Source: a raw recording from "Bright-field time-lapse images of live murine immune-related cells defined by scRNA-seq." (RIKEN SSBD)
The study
Single live mouse cells were filmed in bright field (Nikon Ti2-E inverted microscope, 20x objective), then isolated by an automated cell picker and typed by single-cell RNA sequencing. One set covers three cell lines (T cell, leukemia, hematopoietic progenitor), the other primary blood CD4+ T, CD8+ T and B cells.

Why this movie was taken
It is one recording of many, in a collection pairing live images of single cells with sequencing-defined types; it was not chosen for any event. This cell was typed as the leukemia line; the three lines were apparently imaged as a mixture (inferred from the file name). No treatment, control or stimulus is recorded; medium, temperature and substrate are unknown. Single greyscale panel, one focal plane, no fluorescent marker; brightness is optical contrast and depends on focus. 30 frames, 1 min apart, 0 to 29 min. The field is a 32 x 32 µm crop, enlarged 4x (0.08 µm per pixel as shown; original 0.32 µm), with fixed contrast. The crop appears re-centred on the cell in each frame (inferred), so travel across the dish cannot be read. Any other cell in view is of unknown type.

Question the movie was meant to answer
No specific question is recorded; in general, what do the shape, outline and visible internal texture of this cell look like over 29 min, and do they change?

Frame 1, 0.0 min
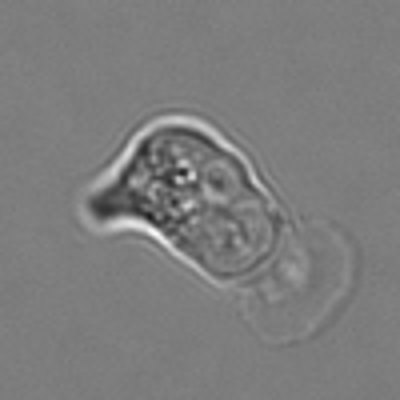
This leukemia-line cell is polarised, with a thin sheet at one end and a narrow tail at the other, as in a crawling white blood cell. The flat, organelle-poor sheet, reaching about 6 µm beyond the thicker body, is probably a lamellipodium. In other motile leukocytes, branched actin growing against the membrane pushes such a sheet forward, while myosin II contracts the cortex at the rear and draws it into a uropod. The tapered, optically dense tail fits that rear, though a single frame cannot show which end leads, and re-centring of the crop hides travel.

The organelles are sorted along the same axis. Refractile granules and vesicles, perhaps lysosomes, lipid droplets and mitochondria, crowd between the tail and mid-body. The smoother, mottled rounded region next to the sheet is probably the nucleus, its dark patches possibly nucleoli or chromatin. A separate ring about 3 µm across with a dark centre could be a vacuole or a nuclear lobe; without a label I cannot decide.

The sharp, continuous outline and the organised interior suggest an intact, living cell. With no recorded stimulus, the recording asks how far this leukemia cell keeps or remodels its polarity, outline and internal texture over 29 minutes.

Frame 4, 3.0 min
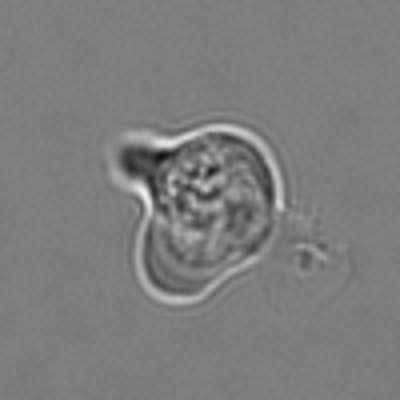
The cell keeps its rear but rebuilds its front within minutes, so its two poles differ in stability. By 1 min the broad flat sheet has given way to narrow, folded lobes. At 2 min that end is a pointed web with fine threads, possibly retraction fibres left at adhesion sites, and by 3 min only a faint thin sheet remains there. Ruffling and retraction would do this if the actin sheet lost adhesion or its assembly slowed.

Meanwhile the body shortens and rounds, and between 2 and 3 min it pushes out a smooth, organelle-free lobe about 5 µm wide on its flank. The round outline and clear interior suggest a bleb, in which myosin-driven pressure pushes membrane off the cortex, but a blunt actin-filled pseudopod would look similar.

The dense tail persists throughout with granules still crowded near it, which strengthens the uropod reading. The small ring can no longer be followed, so its identity stays open.

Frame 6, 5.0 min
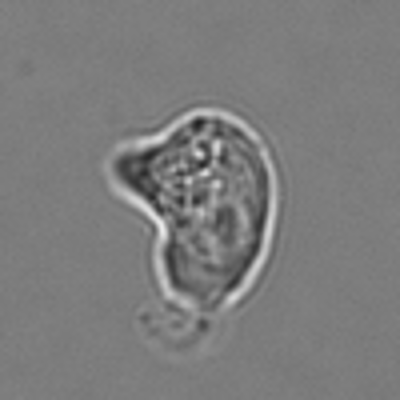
The cell is turning: it builds a new front to one side while keeping the same rear. By 4 min the smooth flank lobe is gone and a ruffled, thin sheet about 6 µm long projects between the lobe's former site and the old front. By 5 min the sheet is shorter and sits farther round the body, about a right angle from the tail. The body has bent toward it, and its leading 3 µm or so is now a smooth, organelle-poor extension with the sheet at its tip. Cytoplasm has probably pushed in behind the sheet. The sheet's dark spots are probably membrane folds or contacts with the substrate. Local actin assembly shifting along the edge, perhaps under Rac control, would swing the front this way. The lobe's loss within a minute suits a bleb, but a retracting pseudopod is not excluded.

The tail shortens to a dense stub at 4 min, then becomes a broader wedge, so the rear persists in place but not in shape. Granules stay beside it. A dark patch recurs in the smoother region ahead of them, supporting a nucleus, possibly with a nucleolus.

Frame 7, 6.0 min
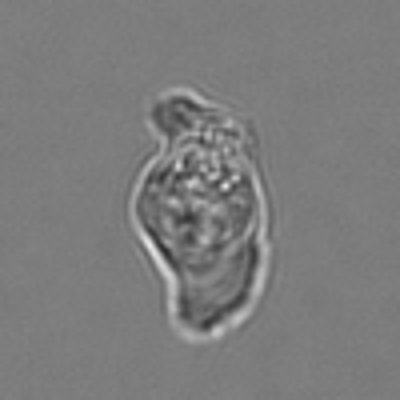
The cell completes its turn by bringing its rear into line behind the new front. At 5 min the tail stood at about a right angle to the front; now the dense stub lies almost opposite it, set off by a narrower waist, and the granules have come round with it, some lying beside the stub itself. Myosin II contraction at the rear probably draws the tail in behind the advancing body.

The front grows as well: the smooth, organelle-free extension behind the sheet at 5 min lengthens from about 3 to 6 µm, and the thin ruffled sheet at its tip is gone. This favours cytoplasm filling the ground the sheet had covered, though a new actin-rich pseudopod could have pushed out beside it. A curved inner boundary separates the lobe from the mottled body. It could be the nuclear edge, or a cortex left behind as a bleb expanded.

The mottled region, still holding dark patches, sits between granules and lobe, consistent with a nucleus carried ahead of the uropod, the usual order in migrating leukocytes.

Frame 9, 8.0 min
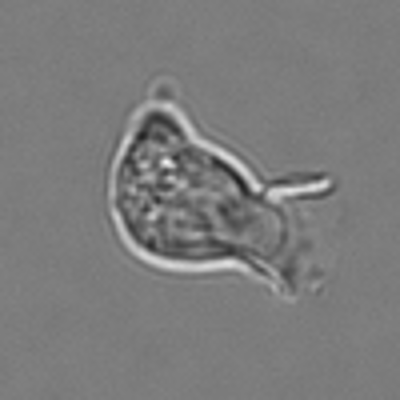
The cell remakes its front twice in two minutes: the new front stays roughly opposite the rear at 7 min, then swings away at 8 min. By 7 min a faint, ruffled sheet about 5 µm long replaces the smooth lobe. The lobe may have thinned and spread, or retracted as new actin pushed out a sheet. The rear stub merges into a rounded back as the body compacts, perhaps through cortical contraction.

By 8 min the front lies about 55° off the line through the rear. A refractile rod about 5 µm long and a shorter spike flank a remnant of the faint sheet. They are probably sheet edges that folded or lifted, though actin-bundled protrusions would look similar. Between them, the body pushes forward as a smooth dome, either cytoplasm filling the front or the leading side of the nucleus.

The granules stay at the back, so organelle polarity outlasts each front. The tapered rear now bears a blurred knob about 2 µm wide, probably the uropod tip above or below focus, or a small bleb.

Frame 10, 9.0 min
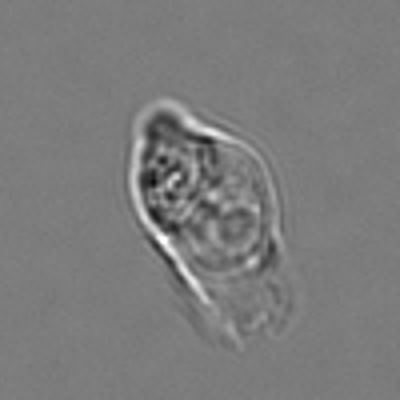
The cell restores a broad front and stretches back into a clear polarised shape, so the folded front at 8 min was brief. The refractile rod is gone and a smooth, convex flank occupies that side, consistent with a lifted edge being resorbed or settling back. A thin, ruffled sheet now extends about 6 µm past the thick body, bordered on its opposite side by a long, straight refractile margin, perhaps the earlier spike lengthened into a folded edge under tension. Renewed actin assembly, biased toward that side, would explain both the spreading and the modest swing of the front.

The thick body ends at the sheet in a rounded contour, and mottled material fills it, which favours the nucleus over cytoplasm for the 8 min dome. Inside lies a ring about 3 µm across, possibly a nucleolus, nuclear fold or overlying vacuole; I cannot tell whether it is the ring seen at 0 min.

Granules remain packed behind, and the blurred knob has merged into a blunt, dense rear, as a retracted uropod tip or bleb would.

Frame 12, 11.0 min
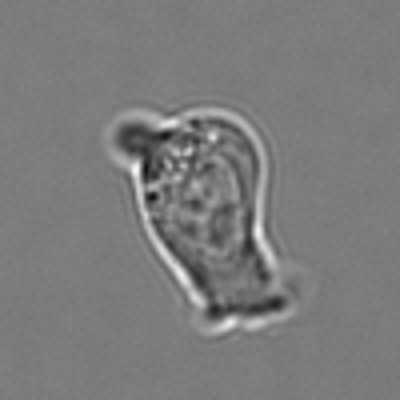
The cell collapses its front and rebuilds it on the same side, so its polarity outlasts the loss of the sheet. By 10 min the sheet is gone and the body has rounded to about 11 µm across, with a scalloped front margin, as lost adhesion plus cortical contraction could produce. By 11 min it has stretched out again as a thick, granule-free trunk. The trunk ends in a dense bar about 6 µm wide, probably a folded or lifted actin-rich edge, although a contracting front margin would look similar.

The nucleus is now clearer: an oval contour about 8 µm long encloses dark patches and lies along the trunk, as if drawn out with the body. One patch could be the earlier ring, which would favour a nucleolus.

At the rear, the knob stands out again on a neck, then swings to one flank with granules still beside it. Its return favours a persistent uropod, probably raised out of focus, over a passing bleb, though a re-inflated bleb is possible.

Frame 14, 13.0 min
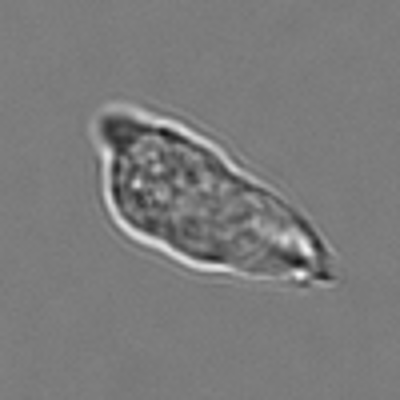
The cell shortens and then stretches again, turning its front while keeping its rear. By 12 min the dense front bar is gone and the trunk has drawn back to a blunt end, so the bar was a transient fold or contracting margin. By 13 min the cell is a spindle about 23 µm long including the tail, up from roughly 17 µm, with its axis swung about 30°. Its front tapers to a streaked, refractile tip, probably a narrow protrusion with folded edges. Actin-driven extension and cortical squeezing of the flanks could both produce this shape.

The rear knob broadens into a dense wedge at the same corner, with granules still nearby, further favouring a uropod over a passing bleb.

At 12 min curved contours separate the mottled nucleus from the clear front. By 13 min this boundary is lost and mottling extends forward. The nucleus may have deformed or organelles mixed forward, but a focus change could also hide the boundary.

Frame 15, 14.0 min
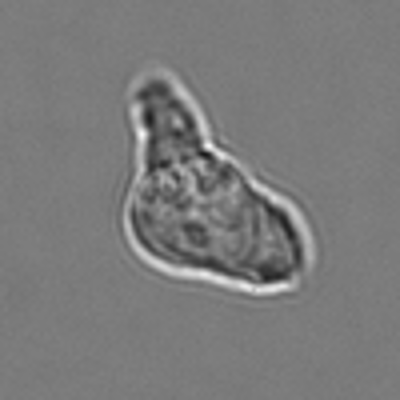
The cell draws in its front and lengthens its rear, so this time the usually steadier pole changes most. The streaked, pointed tip has become a blunt, rounded end, consistent with a narrow protrusion collapsing into the body. Meanwhile the dense wedge has become a stalk about 7 µm long and 4 to 5 µm wide, bent off the body axis and joined to it by a sharp shoulder. Its internal spots, including a bright granule, show that it holds cytoplasm. An attached uropod could be stretched as the body pulls away, or cortical contraction could squeeze cytoplasm into it. A new protrusion beginning to reverse polarity is also possible; re-centring hides which end moved.

Most granules remain in the body at the stalk's base, with the probable nucleus ahead. The nucleus shows a dark, ring-like patch about 2 µm across, probably a nucleolus. Curved contours again separate it from the clearer front, so the boundary lost at 13 min was probably blurred by deformation or focus, rather than erased by lasting organelle mixing.

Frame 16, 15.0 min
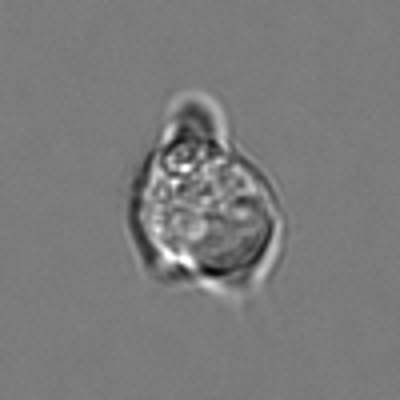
The cell rounds up and retracts its rear stalk, which argues against the polarity reversal I raised at 14 min. Overall length falls from about 20 to 15 µm as the blunt front collapses into a body about 12 µm wide. The stalk halves to a smooth, out-of-focus knob about 3.5 µm long, still next to the granules. Cortical contraction with loss of adhesion would shorten both ends together and may push cytoplasm from the stalk back into the body.

Opposite the knob, faint thin margins now skirt the body, and a dark fold lines one flank. They are probably a new lamellipodial sheet, though membrane left slack by retraction is possible.

Granules spread through the rear half. A ring about 3.5 µm across with a bright spot sits at the knob's base, perhaps a vacuole or clustered vesicles. The smoother rounded region ahead is probably the nucleus, but its ring-like patch is no longer clear; rounding may have shifted the focal level.

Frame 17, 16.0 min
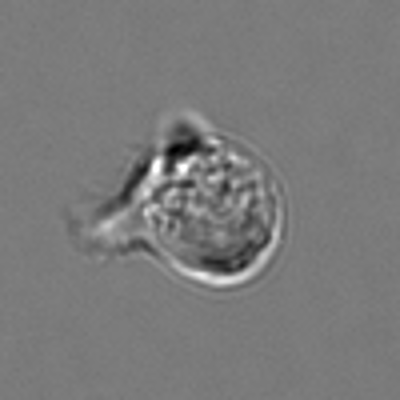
The cell starts a new front from its side, about 75° from the rear knob, while the rest of the body rounds up. An organelle-poor, triangular sheet now reaches about 6 µm out from a body roughly 11 µm across and ends in a faint, ragged edge, as a ruffling lamellipodium would. It arises on the flank that carried the dark fold at 15 min, so that fold may have been a sheet edge that has since unfolded, with local actin assembly extending it. The thin margins opposite the knob have given way to a smooth, round contour. They were therefore either slack membrane or a short-lived sheet, not a lasting front.

The knob shrinks to about 2 µm but stays in place, as a retracting uropod would, and a bright granule remains at its base. The ring there is no longer distinct. Granules border both the knob and the new sheet, so the interior has not yet lined up with this front. The smoother, probably nuclear region lies away from the knob, but its boundary is unclear.

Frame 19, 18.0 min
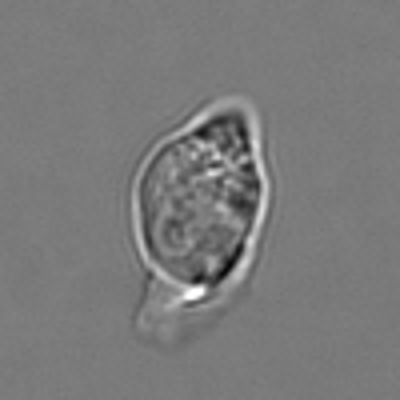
The cell abandons its side front and rebuilds one opposite the rear, so the sheet at 16 min did not complete a turn. By 17 min that sheet is gone and a broad, faintly streaked one reaches about 8 µm out opposite the knob. Refractile granules still line the flank it left, so the front probably moved relative to the body, by competing actin assembly or sliding along the edge, rather than the whole cell rotating.

By 18 min the sheet has shortened to about 5 µm, with a refractile fold at its base, as ruffling or partial retraction would give. The body lengthens from about 13 to 15 µm, and the knob merges into a tapered rear packed with granules. Rear contraction probably helps gather the uropod into the body.

The smoother, probable nucleus now lies behind the sheet, restoring the front-to-rear order. It contains a ring about 3 µm across with a dark centre, consistent with a nucleolus, though an overlying vacuole remains possible.

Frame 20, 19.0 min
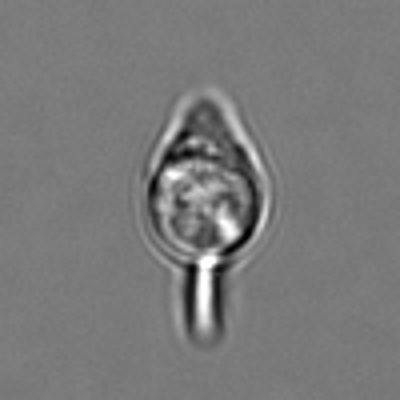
The cell keeps its front-to-rear axis but changes how its front sheet sits. In place of the thin sheet, a straight, highly refractile rod about 7 µm long and 2 to 3 µm wide projects opposite the rear. It continues from where the refractile fold lay at 18 min, so the sheet has probably folded up, or the cell has rolled about its long axis, presenting the sheet edge-on. Lost adhesion would permit either; a newly formed actin-bundled protrusion is less likely but possible. An intense refractile streak about 2 µm long lies over the body near the rod's base, more like a second fold of membrane than a granule.

The body contracts from about 15 to 13 µm and narrows into a teardrop. A sharp, round contour about 7 to 8 µm across now encloses mottled material. It probably outlines the nucleus, although the rounded, thicker part of the body inside a thin rim would look similar. The rear forms a smoother, blunt cone with few granules behind that contour, and for the first time the coarser texture lies toward the front. Granules may have shifted forward, but rolling, refocusing or the bright folds could equally give this impression. The ring can no longer be identified.

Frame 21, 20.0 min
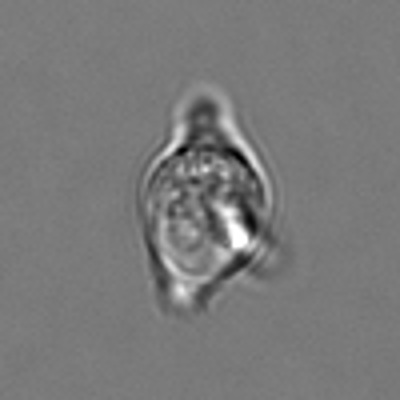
The cell breaks up its folded front and narrows its rear, keeping the same long axis. In place of the 7 µm rod there is a short, dense stub about 2.5 µm long and a faint, blurred flap on the adjoining flank, with a straight dark margin running between them. The rod has probably collapsed or opened into two corners of one sheet, though two separate new protrusions are possible. A refractile streak beside the flap, about 2 µm long at 19 min, is now about 4 µm long; it is probably a fold lying over the body, but a large inclusion would look similar.

The rear stays a smooth cone that widens steadily from its blunt, dense tip, but it is about 1 µm slimmer a few micrometres from the tip than at 19 min. Cortical contraction drawing in the rear could do this; there is no pinched neck. Fine granules again fill the body just ahead of the cone, so they probably moved back or were hidden at 19 min, with no lasting loss of polarity. A smooth oval contour behind the stub, probably the leading side of the nucleus, restores the usual order.

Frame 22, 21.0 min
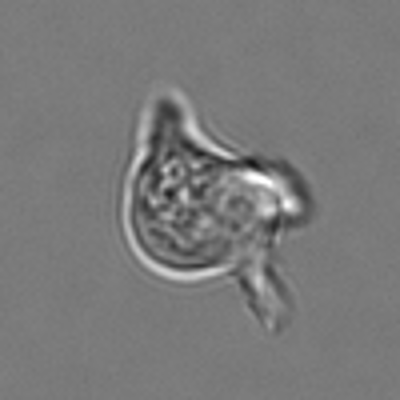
The cell bends its front toward one flank, extending two protrusions while its rear hardly changes. The stub lengthens from about 2.5 to 6 µm into a narrow, dark-edged projection, and the faint flap becomes a hooked lobe about 3 to 4 µm long. They stay roughly 65 to 70° apart while both move about 30° toward the same flank relative to the rear, which favours two corners of one folded front. Actin assembly at two competing sites could also produce them. The refractile streak now follows the lobe's curved margin, favouring a fold over an inclusion.

The rear remains a tapered cone whose width matches that at 20 min to within about 0.5 µm. This minute's remodelling is therefore confined to the front, as expected if protrusion there is controlled separately from the contractile rear.

Refractile granules remain at the cone's base and along the smooth, rounded flank opposite the lobe. A ring about 3 µm across with a dark centre lies behind the lobe in smoother cytoplasm. It is consistent with a nucleolus in a nucleus shifting toward the new front, though no complete nuclear outline is visible.

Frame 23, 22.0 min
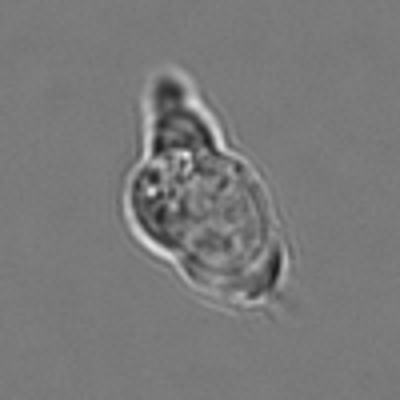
The cell merges its split front into one broad cap and lengthens its rear, recovering a straight polarised axis about 20 µm long. The narrow projection and hooked lobe are gone, and the refractile fold with them. A smooth, organelle-poor front now extends about 3 µm beyond the body's inner contour. Cytoplasm and nucleus have probably moved into the folded front, filling it out, though the two protrusions could have retracted while a new front formed between them. Faint threads at its tip may be ruffles or retraction fibres.

The curved inner boundary encloses mottled material about 8 µm across with dark patches. It is probably the nucleus, which supports the forward shift suggested at 21 min, although the ring can no longer be identified.

The rear cone becomes a stalk about 6.5 µm long with a dense knob beyond a wider collar. Cortical contraction squeezing the uropod, or stretching as the body advances, could produce this shape. Refractile granules stop at its base, so the stalk probably receives cytoplasm but few large organelles.

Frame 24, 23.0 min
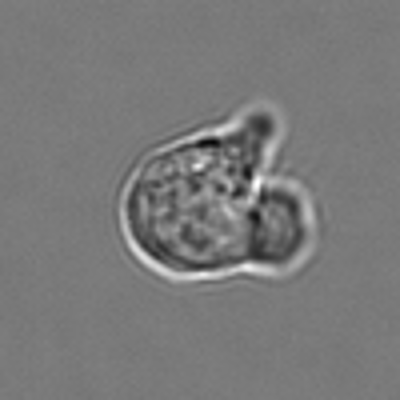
The cell rounds up and loses the straight axis of 22 min, now carrying a smooth lobe close to its rear instead of a front opposite it. The broad cap and its threads are gone. The granule-free lobe, about 6 µm wide, projects about 4 µm from one flank, only about 65° from the rear knob. The cap may have bent round as the body contracted to about 10 µm across. A new bleb is equally plausible, since the lobe has a rounded edge and clear contents, and a dark boundary, perhaps cortex, crosses its base. A deep, refractile cleft separates it from the rear, as localised cortical contraction or simple folding could produce.

The rear stalk shortens into a cone of about 4 to 5 µm, but keeps its blurred, dense knob. Granules now extend into the cone's base, so the stalk does not exclude them for long. Mottled material with dark patches, probably the nucleus, stays in the body and has not entered the lobe.

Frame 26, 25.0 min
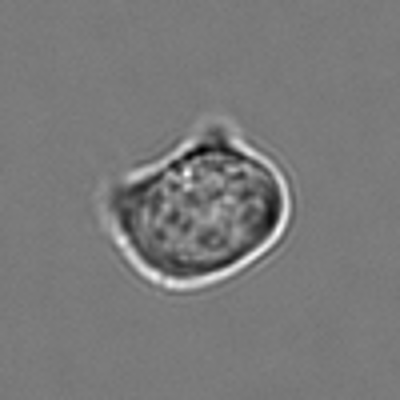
The cell absorbs its flank lobe into the body and then draws in its rear, ending compact and only weakly polarised. By 24 min the cleft has opened into a shallow notch and the boundary across the lobe's base is gone. Mottled contents, probably including the nucleus, now reach a rounded inner contour near the lobe's end. Cytoplasm and nucleus probably pushed into the lobe, as when a bleb or blunt pseudopod is filled from behind, though a retracting bleb could also remove the boundary.

By 25 min that end is smoothly rounded, and a blurred, thin-edged corner points out from the opposite flank, about 90° from the rear. It may be a new protrusion, but the cell could also have rolled about its rear.

The knob, still about 3 µm long at 24 min, shrinks to a faint stub, consistent with uropod retraction or tilting out of focus. A bright granule stays beside it, but the rest of the refractile cluster is less distinct. Away from the stub, a ring about 2.5 µm across is consistent with a nucleolus.

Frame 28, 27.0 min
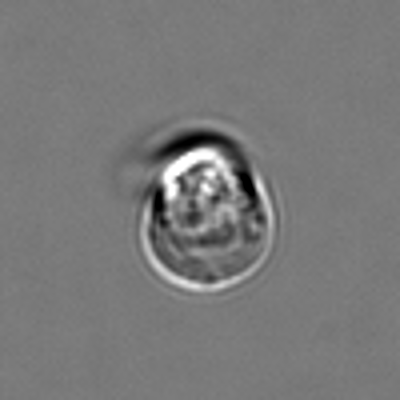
The cell draws in its remaining projections, then probably tips up off the substrate, losing its flat, spread shape. By 26 min the thin-edged corner has been absorbed into a rounded flank and the rear stub has merged into a broad shoulder, so the corner did not become a lasting front. Between 26 and 27 min the body narrows from about 13.5 to 10 µm while its length stays near 12 to 13 µm. If volume is unchanged, the smaller footprint implies a thicker cell, as lost adhesion with cortical contraction would produce.

At 27 min an intense refractile arc and dark cap cover the rear side, with a blurred flap beside them, while the opposite edge stays sharp. This favours one raised end over a general focus shift, though a steep fold or contracted rear could contribute.

Granules are only slightly concentrated toward the rear at 26 min. At 27 min bright ones lie just inside the arc, and a smooth, granule-free crescent fills the opposite end, perhaps a blunt pseudopod or bleb. Organelle polarity may therefore persist, but the arc could itself brighten whatever lies beneath it. The ring, still present at 26 min, is lost, and the nuclear outline is unclear.

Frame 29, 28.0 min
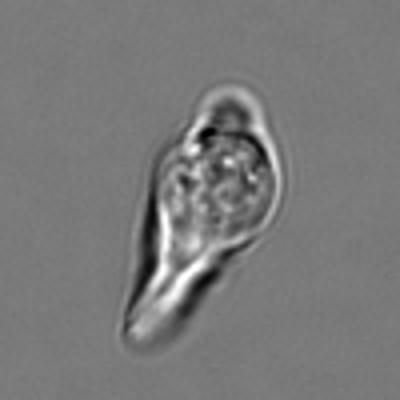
The cell re-extends from its compact form into a polarised shape about 21 µm long, up from about 13 µm, so the rounding was temporary. The intense refractile arc and dark cap vanish as it lengthens, consistent with a raised end settling down. Some of the apparent growth may therefore be length previously hidden by tilt, with actin-driven extension and cortical squeezing adding the rest.

The two ends differ. Beside the bright granules, a smooth lobe about 4 µm long projects beyond a dark boundary, perhaps cortex left behind a bleb, though a blunt pseudopod is possible. At the opposite end, the smooth crescent has given way to a streaked, refractile-edged projection about 8 µm long, resembling earlier folded fronts. Fine granules within the rounded body are denser toward the lobe, so if granules still mark the rear, the long projection is the front. But the projection could be a stretched uropod and the lobe a new front, so polarity is not settled by this frame.

Mottled material, probably including the nucleus, stays in the rounded body. A ring about 2 µm across is visible there again, consistent with a nucleolus.

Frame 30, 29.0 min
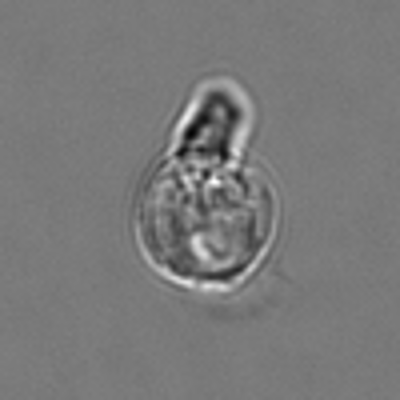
The cell withdraws its long streaked projection and rounds into a body about 11 µm across, while the lobe beside the granules becomes a dense stalk about 6 µm long and 5 µm wide. The stalk resembles the uropods at 14 and 22 min, with granules crowded at its base and dark spots inside. This favours a rear at the granule end and makes a passing bleb less likely, though a growing pseudopod is not excluded. Cortical contraction could squeeze cytoplasm into the stalk as the front collapses.

Opposite it, a faint, blurred flap reaches about 2 to 3 µm past the sharp body margin, perhaps a new sheet or a remnant of the old front. Mottled material, probably including the nucleus, fills the body; a bright crescent there could be a nuclear fold, nucleolar edge or vacuole.

Over 29 min, this leukemia cell repeatedly rebuilds its front and reshapes its rear, while granules mostly stay near the rear. Its polarity is therefore more durable than its outline, although re-centring leaves net migration unknown.

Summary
This leukemia-line cell behaves like a crawling leukocyte, with a short-lived front and a more durable rear. Branched actin probably builds the thin, organelle-poor sheets, while myosin II contraction probably rounds the body and shapes the rear into a uropod; neither protein is labelled. At 0 min a broad sheet lies opposite a dense tail. The sheet folds within a minute, and by 4 to 6 min the cell turns: a new front forms to one side and the rear swings in behind it. Sheets or folded fronts return at 7, 9, 11, 13, 17 and 19 min; between them the front folds or swings aside (8 min) or the cell shortens or rounds (10, 12, 15 min). A side front at 16 min fails within a minute. The rear lengthens into a stalk at 14 and 22 min and retracts after each. The cell is compact by 25 min and probably tips up at 27 min. It re-extends at 28 min, then rounds at 29 min with a stalk at its granule-rich end. After the turn at 6 min the rear stays within a sector of about 95°. Granules mostly stay near it, and the probable nucleus usually lies ahead of them.

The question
The movie answers the descriptive question partly. Outline is answered clearly: it changes almost every minute, from polarised with a sheet (0, 9 min) to rounded with a side front (16 min), elongated with a stalk (22 min) and round with a stalk (29 min). Texture is answered partly. Refractile granules next to the rear and a smoother, mottled region recur in most frames, but nuclear boundaries and rings come and go, and focus or rolling could cause that. Net migration, organelle identity and cell thickness cannot be read from a re-centred, unlabelled single plane. In three other recordings of this line, two cells also carry a rear knob or stalk with granules near its base and short-lived, folded fronts; the third is mostly round and shows a small rear cone only in its last third. One T-line cell and one progenitor-line cell stay rounder, without a lasting stalk. So few cells suggest, but do not establish, that the stalk is typical of the line.

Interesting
1. Granules stay near the rear while fronts come and go: texture is coarser in the rear half in most frames. The exceptions are 19, 20 and 28 min, when bright folds interfere, and 26 min, when it is nearly even. In other leukocytes, lysosomes move to the uropod and support myosin II activity there (dendritic cells, PMC8184920), and the centrosome sits behind the nucleus (T cells, PMC2808253), so the granules may be held there and help preserve polarity. I am fairly sure of the pattern, unsure of the cause. Label lysosomes, centrosome and nucleus, then depolymerise microtubules with and without a ROCK inhibitor, because nocodazole also activates RhoA (PMC2808253).

2. Stalks of 6 µm or more appear at 14, 22 and 29 min. The spacing looks regular, but none forms in the first 13 min, the second follows a rear cone already present at 19 to 21 min, and another leukemia cell keeps a stalk almost continuously for 15 min. Chance, or stretching as the body advances, is as likely as a contraction cycle. Film for hours with a myosin II reporter, test for periodicity, and inhibit ROCK.

3. Fronts often fold or collapse within 1 to 2 min (8, 11, 19 min), perhaps because adhesion is weak. Similar rods and spikes at the front edge recur in two other leukemia cells, and one of them rounds up with the same refractile arc seen here at 27 min before polarising again. Confidence is moderate for collapse and low for cause. Image contacts by interference reflection on surfaces with and without integrin ligand, with an actin label to separate lost adhesion from slowed assembly.

